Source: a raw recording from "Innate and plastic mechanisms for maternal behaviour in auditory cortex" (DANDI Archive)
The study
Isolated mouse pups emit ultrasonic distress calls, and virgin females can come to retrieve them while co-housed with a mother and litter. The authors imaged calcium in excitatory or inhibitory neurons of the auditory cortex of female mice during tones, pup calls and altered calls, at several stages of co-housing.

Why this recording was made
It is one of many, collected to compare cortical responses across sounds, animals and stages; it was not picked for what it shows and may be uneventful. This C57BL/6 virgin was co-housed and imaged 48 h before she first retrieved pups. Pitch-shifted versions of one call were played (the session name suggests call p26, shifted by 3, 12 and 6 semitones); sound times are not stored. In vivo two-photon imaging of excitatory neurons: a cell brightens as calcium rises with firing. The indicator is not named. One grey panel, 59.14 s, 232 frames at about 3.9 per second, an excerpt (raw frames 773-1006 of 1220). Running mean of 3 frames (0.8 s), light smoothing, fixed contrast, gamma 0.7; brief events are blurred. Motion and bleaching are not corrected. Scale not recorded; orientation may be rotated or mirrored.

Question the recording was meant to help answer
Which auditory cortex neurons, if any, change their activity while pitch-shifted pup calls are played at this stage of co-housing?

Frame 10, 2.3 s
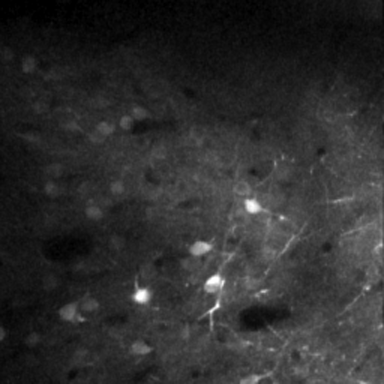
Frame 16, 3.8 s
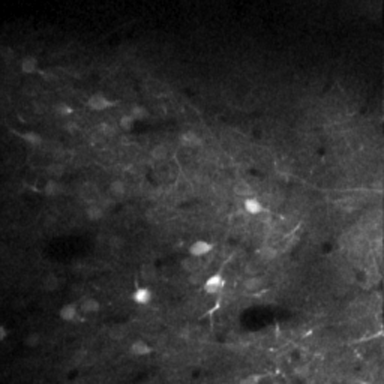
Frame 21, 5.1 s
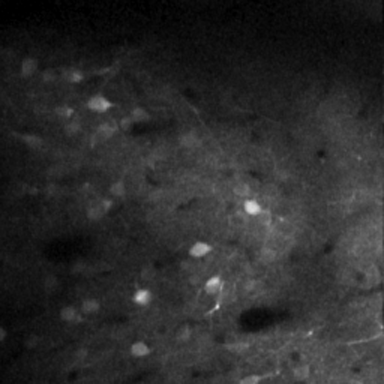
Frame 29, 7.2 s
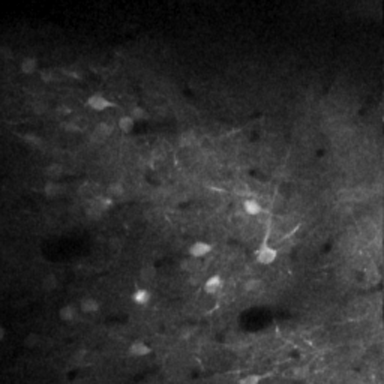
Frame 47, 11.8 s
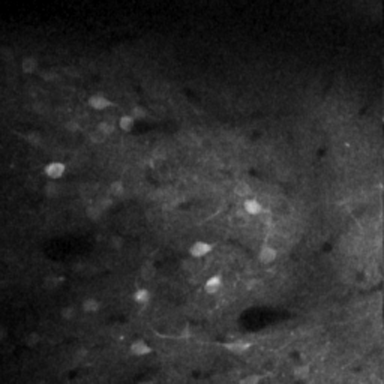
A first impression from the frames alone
One scattered set of cells and processes lights at about 1.5-4 s and again at about 17-22 s. Seen: the forked process, the long horizontal fibre, the same-shaped branched central neurite and the tapering left-edge soma are all bright around 3-4 s. All are bright again around 19-21 s, and most are faint in the frames between. The ring cell under the left bright soma is visible at 1.5 s and 20.2 s, and the pear-shaped neuron gives a modest rise at 18 s. The members are far apart, so they are unlikely to be one cell. Inference: an ensemble is being recruited twice, by a repeated sound or by a recurring spontaneous state. The notes describe the two episodes separately and do not link them. Members do not start at exactly the same moment, the second episode overlaps a small movement near 18 s, and I matched them by eye.

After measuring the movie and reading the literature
Two bursts share cells, but hardly beyond chance
In this one minute-long movie of a mouse's hearing cortex, 9 of 117 separable cells or branches brightened in both of two bursts about 15 seconds apart, but only 3 did so in those bursts alone, and the overlap is not reliably more than chance once inactive regions and the choice of moments are allowed for.

The test that the claim needs, similarity between the two episodes beyond what the movie gives elsewhere, came out against it: corrected p=1.00 for level vectors, and 0.22 against a null 95th percentile of 0.39 for rise vectors. The other needed test, alignment to sound identity and time, cannot be run because sound times are not stored and only this excerpt was available.

The rises are partly as described. Of six named members, four have detected onsets in both windows: the fork, tapering soma, ring cell and pear neuron. The horizontal fibre depends on which fibre is meant, and the branched neurite fails detection in the second window. Ring, pear and the right fibre also rise at other times. Starts are spread over 3-4 s, and two groups of members are uncorrelated frame to frame.

Without hand selection, 9 of 117 clusters have onsets in both episodes against 4.7 expected (p=0.017), and 3 of the 9 have none elsewhere. Among the 91 clusters with any onset the expectation is 6.0, p=0.086. Targeted level similarity weakens as pieces of one cell are merged, p=0.003, 0.035, 0.085. Rise similarity gives p=0.095 and a rate-preserving null p=0.11. There is therefore a hint of shared membership, not more.

The method can find a repeat. About 7.5 and 38 s match at r=0.56, with 0 of 200 null draws as high after whole-movie correction, and 7 of 117 clusters are shared against 1.4 expected; it is partly visible by eye. The corrected level and identity tests miss this repeat, as does strong merging (2 of 71, p=0.13), so their negatives are weak. Its 118-frame spacing is near three 40-frame intervals. That a sound comes every 40 frames is an inference from other movies: folding is significant in 1 of 6 and the onset phase ranks high in 4 of 6. The main movie does not show it by folding. On that grid the second episode starts before its nearest sound.

Running averaging cannot make a 15 s repeat, and nothing suggests a return to the same depth. The excerpt begins with the first episode already rising, so that onset is truncated.

Best reading: two busy moments drew on overlapping parts of a small active set. Cause and mechanism are untested, and this is one movie of one mouse. Recurring ongoing assemblies in auditory cortex are known (PMC9534770), which leaves nothing established as new. The source paper could not be opened.

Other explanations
1. A spontaneous or state-driven assembly recruited twice. For: 9 of 117 against 4.7 expected, targeted level p=0.035. Against: corrected p=1.00, rise p=0.095, active-only p=0.086, two subgroups uncorrelated in derivative, no significant order, two episodes only. About 18%.
2. The same sound played twice. For: a 15.4 s lag equals three 5.12 s intervals. Against: the inferred 10.24 s grid would put sounds near 6.7 and 16.9 s; A is 4-7 s after a grid time and the first B onsets (about 15-16 s) precede one. The grid is weak in this movie (folding below null at 20 and 40 frames), so timing cannot exclude it. About 8%.
3. Return to the same depth. Inactive-pixel pattern correlates 0.873 A to B, within the range of B with other epochs (0.863-0.916), and A resembles every other epoch more (0.926-0.947). B itself departs from all epochs, from activity or a slight depth change. About 3%.
4. Processing. Centred 3-frame averaging spreads an event by about one frame, and cannot make a 15 s repeat; projection not used; display saturation at most 0.2% of pixels. Excerpting matters: the clip starts while A is already rising, so A is truncated and any earlier or later repeats are unseen. About 1% as sole cause.

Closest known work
Nearest opened: PMC9534770 (opened; Filipchuk et al. 2022). Same: ongoing two-photon population patterns in mouse auditory cortex form recurring clusters, distinct from evoked ones in awake mice. Differs: many events and known sound times; here two episodes with inferred times. Left as new: nothing established; only the co-housed virgin context would be new, and that is untested.
PMC12685297 (passages opened): repeats of one sound recruit differing ensembles. PMC10372447 (opened at the abstract passage): network clusters in layer 5 auditory cortex. PMC8387235 (passages opened): same co-housing behaviour, photometry and single units, no ensemble recurrence in passages read. PMC8376248 (abstract only): stable visual cortex ensembles. PMC8186908 (abstract only): evoked patterns recapitulating spontaneous ones.

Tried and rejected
Folding at 20 and 40 frames in the main movie: no excess over null. A-B lag as a special lag: 60 frames is not among the top lags. Shared order: rho 0.30-0.64, none significant. Trial-vector matrix: 800-920 r=0.36, but 840-960 only 0.08, so a three-sound cycle is suggested for one pair, not shown. Depth return, duplicated frames, saturation. One run crashed at its 4.1 s window; repeated with merging in a check. Corrected level and identity nulls miss the positive control and are not relied on.

